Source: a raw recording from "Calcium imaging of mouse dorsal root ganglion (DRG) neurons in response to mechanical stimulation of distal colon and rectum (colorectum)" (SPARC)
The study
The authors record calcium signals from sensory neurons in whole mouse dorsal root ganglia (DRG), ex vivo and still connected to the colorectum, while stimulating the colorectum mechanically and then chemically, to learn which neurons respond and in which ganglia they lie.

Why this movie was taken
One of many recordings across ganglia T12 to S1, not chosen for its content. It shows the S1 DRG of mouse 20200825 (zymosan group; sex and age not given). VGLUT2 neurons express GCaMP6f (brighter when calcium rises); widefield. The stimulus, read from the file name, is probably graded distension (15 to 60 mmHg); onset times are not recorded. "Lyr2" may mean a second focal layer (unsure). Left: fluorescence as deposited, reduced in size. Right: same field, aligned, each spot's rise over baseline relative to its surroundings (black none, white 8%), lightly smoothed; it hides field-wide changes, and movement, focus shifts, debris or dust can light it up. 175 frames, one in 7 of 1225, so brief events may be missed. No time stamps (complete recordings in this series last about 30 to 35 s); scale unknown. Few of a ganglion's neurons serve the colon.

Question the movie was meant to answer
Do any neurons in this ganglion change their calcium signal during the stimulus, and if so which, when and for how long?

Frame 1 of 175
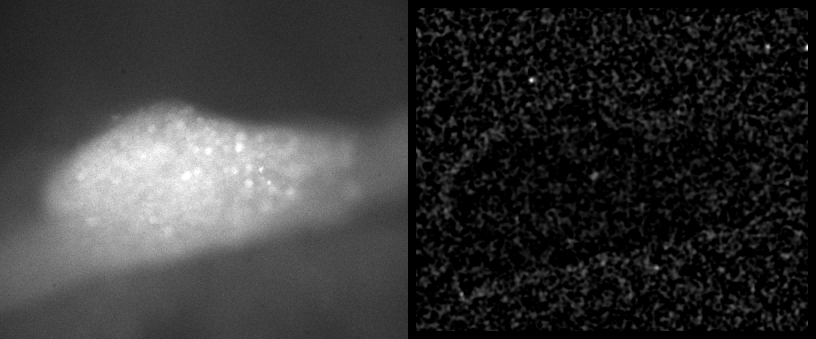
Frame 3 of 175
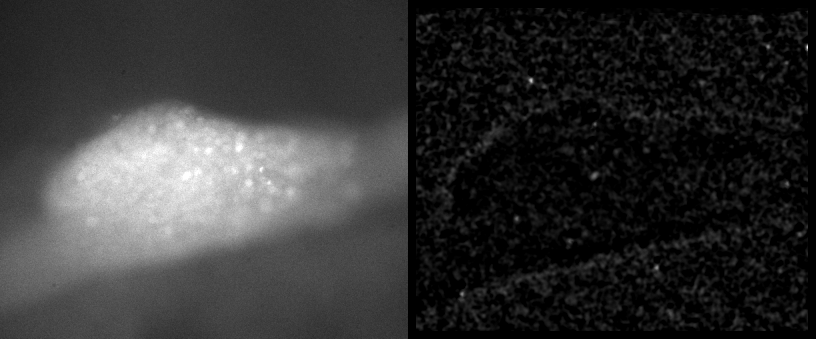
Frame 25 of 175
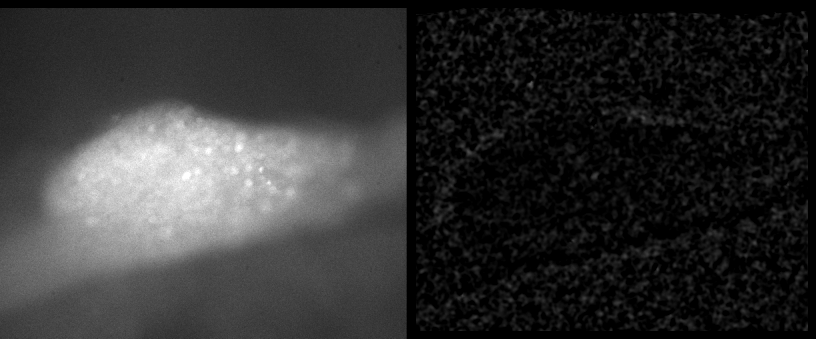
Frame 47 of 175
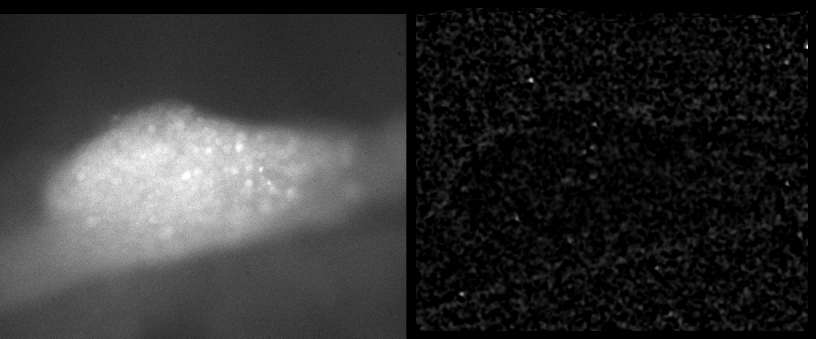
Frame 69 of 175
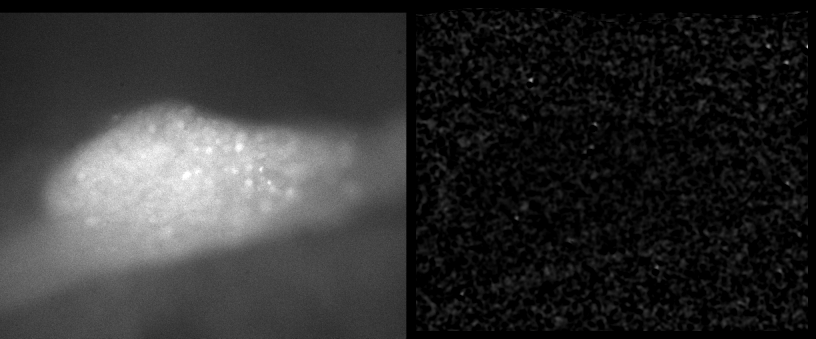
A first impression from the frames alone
One neuron fires a brief burst at the first small shift and stays silent at the later, larger shifts. The change map shows a faint soma-sized spot at frame 10. The notes measure nearly 3% at frame 9, gone by about frame 11, with no neighbour or tissue edge lighting up. They also report the same cell flashing at the same frame in a second recording at another focal layer. A fast rise and decay is the GCaMP6f form of a short burst. Silence at the second and third shifts runs against simple coding of wall tension, where larger steps should drive more firing. Inferred possibilities are a rapidly adapting afferent, a mucosal afferent brushed by the first inflow of fluid, or an ending inactivated or desensitised after the first step. The cell's class and its colonic target are not shown.

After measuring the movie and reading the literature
Gut nerve cell answers only the first nudge
In two recordings of one ganglion, one nerve cell gave a single brief calcium flash just as the tissue first shifted slightly, and no detectable flash at two later shifts, the last of them about three to four times larger.

Gut sensory neurons are usually sorted by how much pressure or stroking they need. Here one S1 neuron flashes once at the start of a run and is then quiet. The pressure log, full-rate frames and a colonic tracer are missing, so its cause, class and target are untested.

What is seen. The count is one clear soma in one mouse, flashing at the first shift in 2 of 2 recordings and at 0 of 4 later shifts. With a surrounding-ring correction it rises from 0 to 3.4% between kept frames 8 and 9, and to 7.8% in the companion recording. Random patches reach at most 1.8%, and it is the strongest event the recordings share within the ganglion mask. It fills a visible soma in the unsmoothed panel, so the change map did not create it. The tissue starts to move near frames 8, 40 and 106, most strongly at 106. A planted copy of the flash at the later steps is recovered, so the silence is meaningful for an event of that size.

What counts against it. Weaker joint rises occur elsewhere at frames 9-10, some near dust. The flash looks about half as long as the paper's single-spike transient, if the run lasts 35 s. The published microscope can film two planes at once, and another cell has weak joint rises at three frames; if the files were simultaneous, the repeat would be one event seen twice. I favour separate trials because displacement differs about twofold on what seems to be the same camera and another cell's strong activity near frame 100 appears in one file only. This is inferred.

What it may mean. Tension or speed alone fits poorly, since the third shift is larger and about as quick. The record names 15 and 60 mmHg, and shifts two and three look like the holds; the first may be inflow or a valve. A mucosal afferent touched by first inflow fits known behaviour: silent at rest, brief burst to light stroking or compression, defined by no response to distension. Desensitisation, another organ's afferent and a chance spike remain open. A burst is not shown.

Literature. The nearest account I opened is PMC6288476. The source text does not describe such a cell. What remains new is a single instance, probably of a known kind.

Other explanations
1) Chance spontaneous spike: about 20%. One randomly timed event per trial would match within a frame about 1-2% of the time (my estimate, not corrected for choosing this cell). Against chance: the coincidence and the absence of other flashes in 175 frames. For it: n=1 cell, and simultaneity is not excluded.
2) Rapidly adapting or velocity-coding afferent: about 10% in its pure form. For: brief response to a step. Against: the third shift is larger and about as quick, yet silent.
3) Desensitisation or inactivation after the first event: about 20%. For: silence at steps 32 and 98 kept frames later. Not testable: trial order and rest between trials unknown.
4) The first shift is a different stimulus (inflow, valve) and only the second and third are distensions: about 50%. For: the record names 15 and 60 mmHg; shifts two and three are held and largely reversed, while the first leaves a lasting offset. Against: the log is absent and drift or creep could leave the offset.
5) Movement, focus or dust artefact: under 3% for this soma. For: it coincides with movement, and weaker joint rises elsewhere may be dust. Against: filled soma, return to baseline while the tissue stays displaced, nothing at larger shifts.
6) Afferent of another organ or tissue tugged by the preparation: about 15%. No evidence for or against; no tracer.
Items 2, 3, 4 and 6 overlap and do not sum to one.

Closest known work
Nearest: PMC6288476, review (opened in passages). Same: colorectal mucosal afferents are silent at rest and give a brief burst to light stroking or compression; mesenteric afferents often adapt rapidly to distension. Differs: mesenteric units are splanchnic, and no first-event-only response in a distension run is described in those passages. Left as new: only that one sacral soma answers the first event and not two later ones.
PMC6513768 (opened in passages), same laboratory. Same: GCaMP6f in S1, with mucosal neurons defined by shear and not distension. Differs: no run-onset response in passages read.
PMC7991386 (opened, source). Same method and classes; no such cell in the text.
PMC3791392 (opened in passages). Maintained discharge of rectal endings to maintained stretch; this cell is silent during held shifts.
PMC5298880 (opened in passages). Human rectal afferents to probing; not informative here.

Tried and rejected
Tracking one dust spot jumped between targets and a template tracker failed in Lyr2 around the third shift; three-spot tracking replaced them. A check split the other movies' panels wrongly and was redone as a check. A simple event scan gave 367 events in Lyr2, mostly noise, edges and movement, so it was replaced by the joint scan. Signals at (345,153), (232,231) and x near 398 follow the third shift and look like edge or focus effects; they were not counted as neurons. No further test of simultaneity was run before this resubmission.

